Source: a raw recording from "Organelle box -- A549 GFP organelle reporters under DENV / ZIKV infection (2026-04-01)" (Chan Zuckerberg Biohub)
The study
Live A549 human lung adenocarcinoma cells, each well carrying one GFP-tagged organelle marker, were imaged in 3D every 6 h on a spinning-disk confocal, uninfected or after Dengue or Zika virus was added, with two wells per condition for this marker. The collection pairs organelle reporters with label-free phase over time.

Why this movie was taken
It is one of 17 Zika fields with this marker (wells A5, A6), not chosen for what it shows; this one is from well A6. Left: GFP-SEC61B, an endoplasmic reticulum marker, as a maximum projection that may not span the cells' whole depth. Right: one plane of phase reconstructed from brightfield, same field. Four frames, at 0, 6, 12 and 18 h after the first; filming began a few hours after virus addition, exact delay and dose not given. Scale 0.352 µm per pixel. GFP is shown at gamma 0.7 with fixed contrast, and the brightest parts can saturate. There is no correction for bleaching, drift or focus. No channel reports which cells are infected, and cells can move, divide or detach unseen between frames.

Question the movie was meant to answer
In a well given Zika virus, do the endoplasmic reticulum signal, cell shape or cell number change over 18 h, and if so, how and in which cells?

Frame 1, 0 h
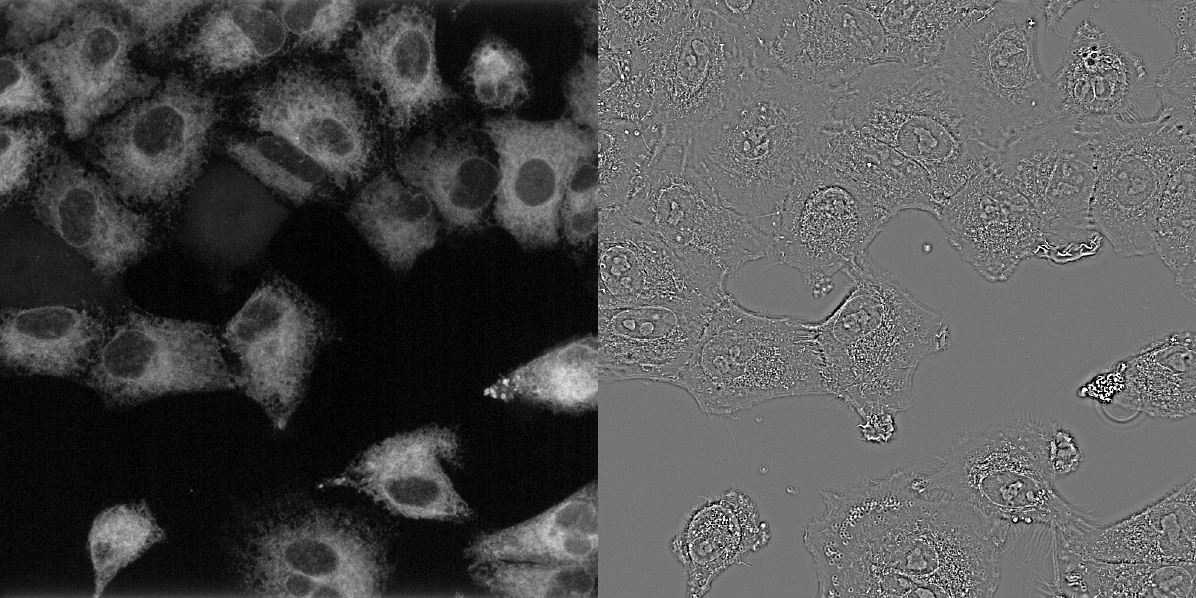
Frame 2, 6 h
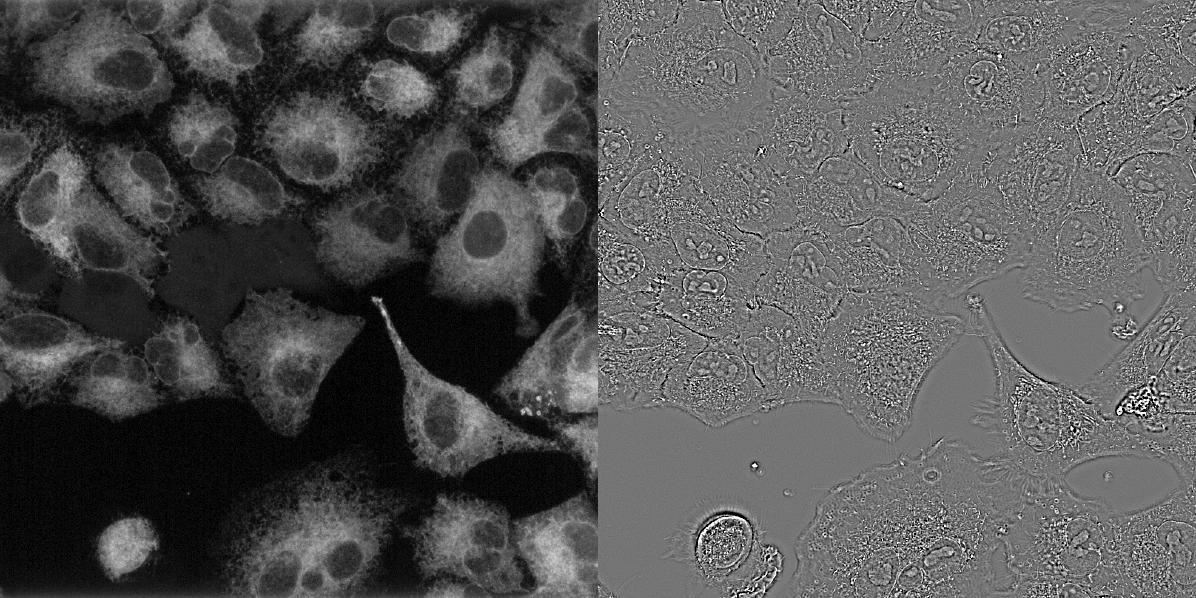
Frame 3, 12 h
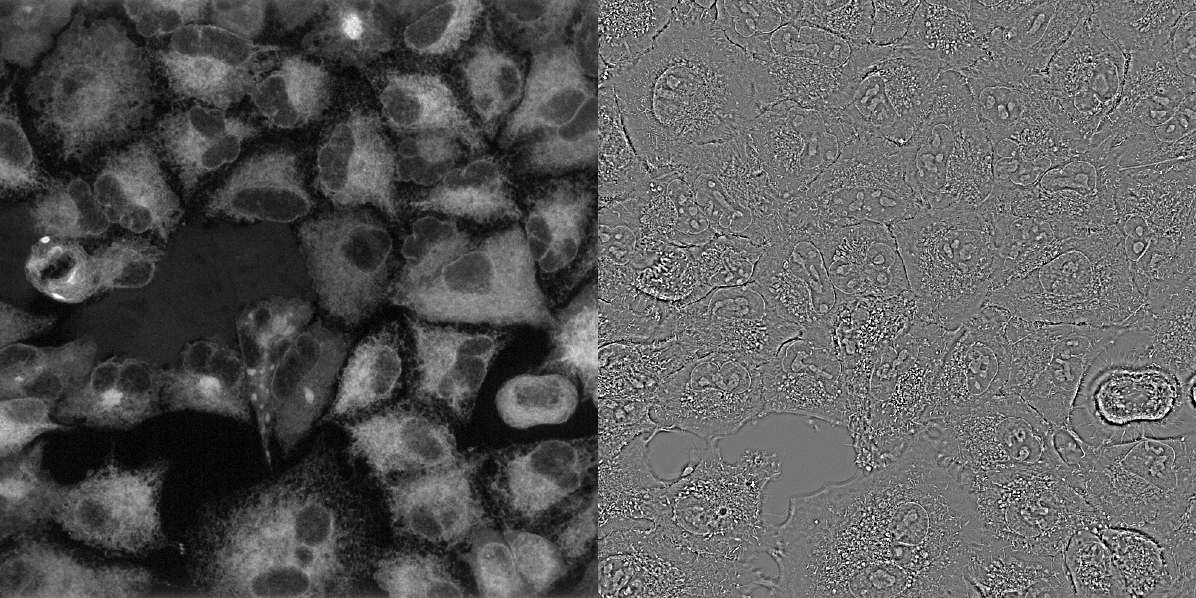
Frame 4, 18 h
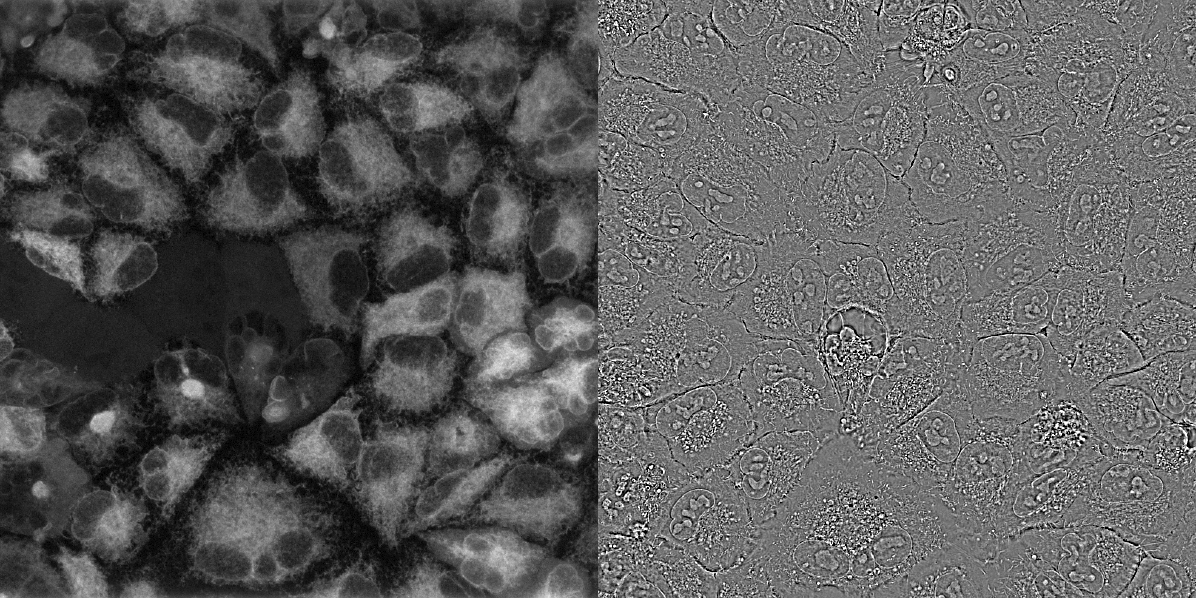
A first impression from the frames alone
Compact SEC61B-rich foci appear by 12 h and follow opposite fates: two enlarge and round up while others dim or shrink. Frames: no compact juxtanuclear foci at 0 or 6 h. At 12 h several cells have them. By 18 h the foci in two neighbouring cells, probably the same cells, are larger and rounder, while the elongated focus in a cell to their right is dimmer and the bright one near the top is smaller. Notes: companion infected fields show similar foci and three uninfected fields do not. Established knowledge: Zika gathers ER into perinuclear replication compartments. Inference: the foci are probably linked to infection, but fading within 6 h would be unexpected for a compartment that only grows. It could mean disassembly, ER-phagy, movement out of the imaged depth, or death.

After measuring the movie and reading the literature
Infected cells' ER clumps grow, or fade
After Zika virus was added, bright clumps of endoplasmic reticulum appeared beside the nucleus by 12 h; of six followed for the next six hours in this field, two grew and four faded, two of the four in cells that looked to be dying.

The tests that would settle this, a virus label, a death dye and full z-stacks, do not exist for these movies, and texture was not scored blind.

In this Zika field the ER looks ordinary at 0 and 6 h. By 12 h several neighbouring cells, and one at the top, carry a compact SEC61B focus beside the nucleus. Of six foci followed to 18 h, two grew (31 to 47 and 31 to 39 µm²) and four faded, including the one to their right (excess 28 to 8) and the top one (182 to 60). A fixed-radius measure agrees in all six. The first reader's observation therefore holds, except that the growing foci became smoother in outline, not less elongated.

The foci go with virus in the fields opened: 4 of 4 virus fields, clear in 0 of 2 uninfected. Onset varies; some foci are visible by 6 h in the other-well Zika and the Dengue field. Perinuclear ER concentration is well described for flaviviruses, live and with this marker. Calling these foci replication compartments is inference.

Host state may sort the fates. Both growing foci sit in cells with net-like ER. Of the four that faded, two are in cells that by 18 h had blebbed (D) or rounded around vacuoles (F). The other two, C and E, already looked smooth at 12 h (texture 0.069 and 0.083 against 0.135 at similar brightness). In a second field of the same well, two foci in smooth cells, G and H, also faded.

Several measurements go against a simple rule. D was net-like at 12 h and faded. In the second field one focus was mixed (I) and one rose in a smooth cell (J, doubtful match). A fresh focus sits in a smooth cell at 18 h. A cruder annulus texture did not separate E or F. Ordinary bright cells, including uninfected ones, also read as low texture, so only matched-brightness comparisons count.

Could the projection make this? It cannot easily produce foci only in virus wells, nor growth and fading in one frame. But a maximum projection that misses part of a cell could make its ER smooth and its focus dim together, and that remains a real rival, as do 6 h gaps.

The nearest paper opened, PMC10754076, already shows clusters growing and others disappearing as they merge. What is left is a suggestion from ten foci in two fields of one well that fading marks a late or dying host. It is worth testing with 10-15 min full-depth imaging, a death dye, a virus reporter, and texture scored before fate.

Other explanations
1. Depth, focus or cell rounding, about 0.22 as the main cause. For: a cell partly outside the imaged depth would show both a smooth haze and a dimmer focus, and F rounds up. Against: A and B grow in the same frames, and phase near C and E looks sharp, though phase is another plane and channel. Needs z-stacks.
2. Disassembly or ER-phagy in a living cell, about 0.1. For: C, E, G and H fade without obvious rounding in phase. Against: a review reports that Zika protease blocks FAM134B-driven ER-phagy (PMC6971992). No lysosome or autophagy marker here.
3. Merging or moving of small compartments, about 0.05. Published for Zika and possible for F's many foci. C and D are single foci and lose excess.
4. Wrong cell matching over 6 h, about 0.08. Possible for E, I and J; unlikely for A and B, whose order and neighbours are kept.
5. Bleaching, saturation or display, under 0.02: flat median intensity, no saturated pixels, opposite signs in one frame.
6. Foci from overexpression or crowding, under 0.05: uninfected fields also get denser without clear foci, but only 2 were opened.

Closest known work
Nearest: PMC10754076 (opened), live ER imaging of Zika-infected HeLa cells. ER clusters appear from about 16 h, grow, merge and converge near the nucleus; most small ones disappear as the central one is established. Same: timing, growth, position, and some clusters vanishing. Differs: there vanishing goes with merging and total area rises; here single foci lose signal. What is left as new is only the possible link between fading and host-cell state.
PMC7708840 (opened): Sec61β-GFP, fixed U87 cells, 48 h; dense perinuclear ER with dsRNA. No time course in the passages read.
PMC9640912 (opened): live Dengue, U2OS; perinuclear ER signal rises over 20 h, not in mock. No fading foci in the passages read.
PMC11915877 (opened): JEV concentrates ER in several lines including A549; endpoints in the passages read.
PMC6971992 (opened): review; ER vacuolisation, paraptosis-like death, FAM134B cleavage.
PMC12699421 (opened) and PMC13517270 (opened): no useful match to the search words.
PMC8435300 (not opened, abstract only): EM of Zika factories with deranged ER.

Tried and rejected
A simple threshold detector gave dozens of hits in ordinary ER; the compactness detector still catches edges, rounded cells and vesicles, so its counts are a guide only.
Annulus texture at 12 h mixes nuclei and neighbours: C 0.107, G 0.100, H 0.108, I 0.105, J 0.098; A 0.141, B 0.118, D 0.129; but E 0.126 and F 0.145 do not fit. C's annulus rose to 0.148 at 18 h.
Hand patches for B, C2, F, I, C18 and I18 missed the intended cytoplasm and are not used, so B's net-like state is by eye and annulus only. Texture falls with brightness: ordinary bright cells read 0.068-0.099, two uninfected ones 0.068 and 0.091. Low texture is therefore informative only at matched brightness, and J (0.084 at 0.225) is close to an uninfected cell (0.091 at 0.221).
The 18 h contours for I and J catch neighbouring structures. K and L were not followed.
Whole-field smooth fraction did not separate infected from uninfected.

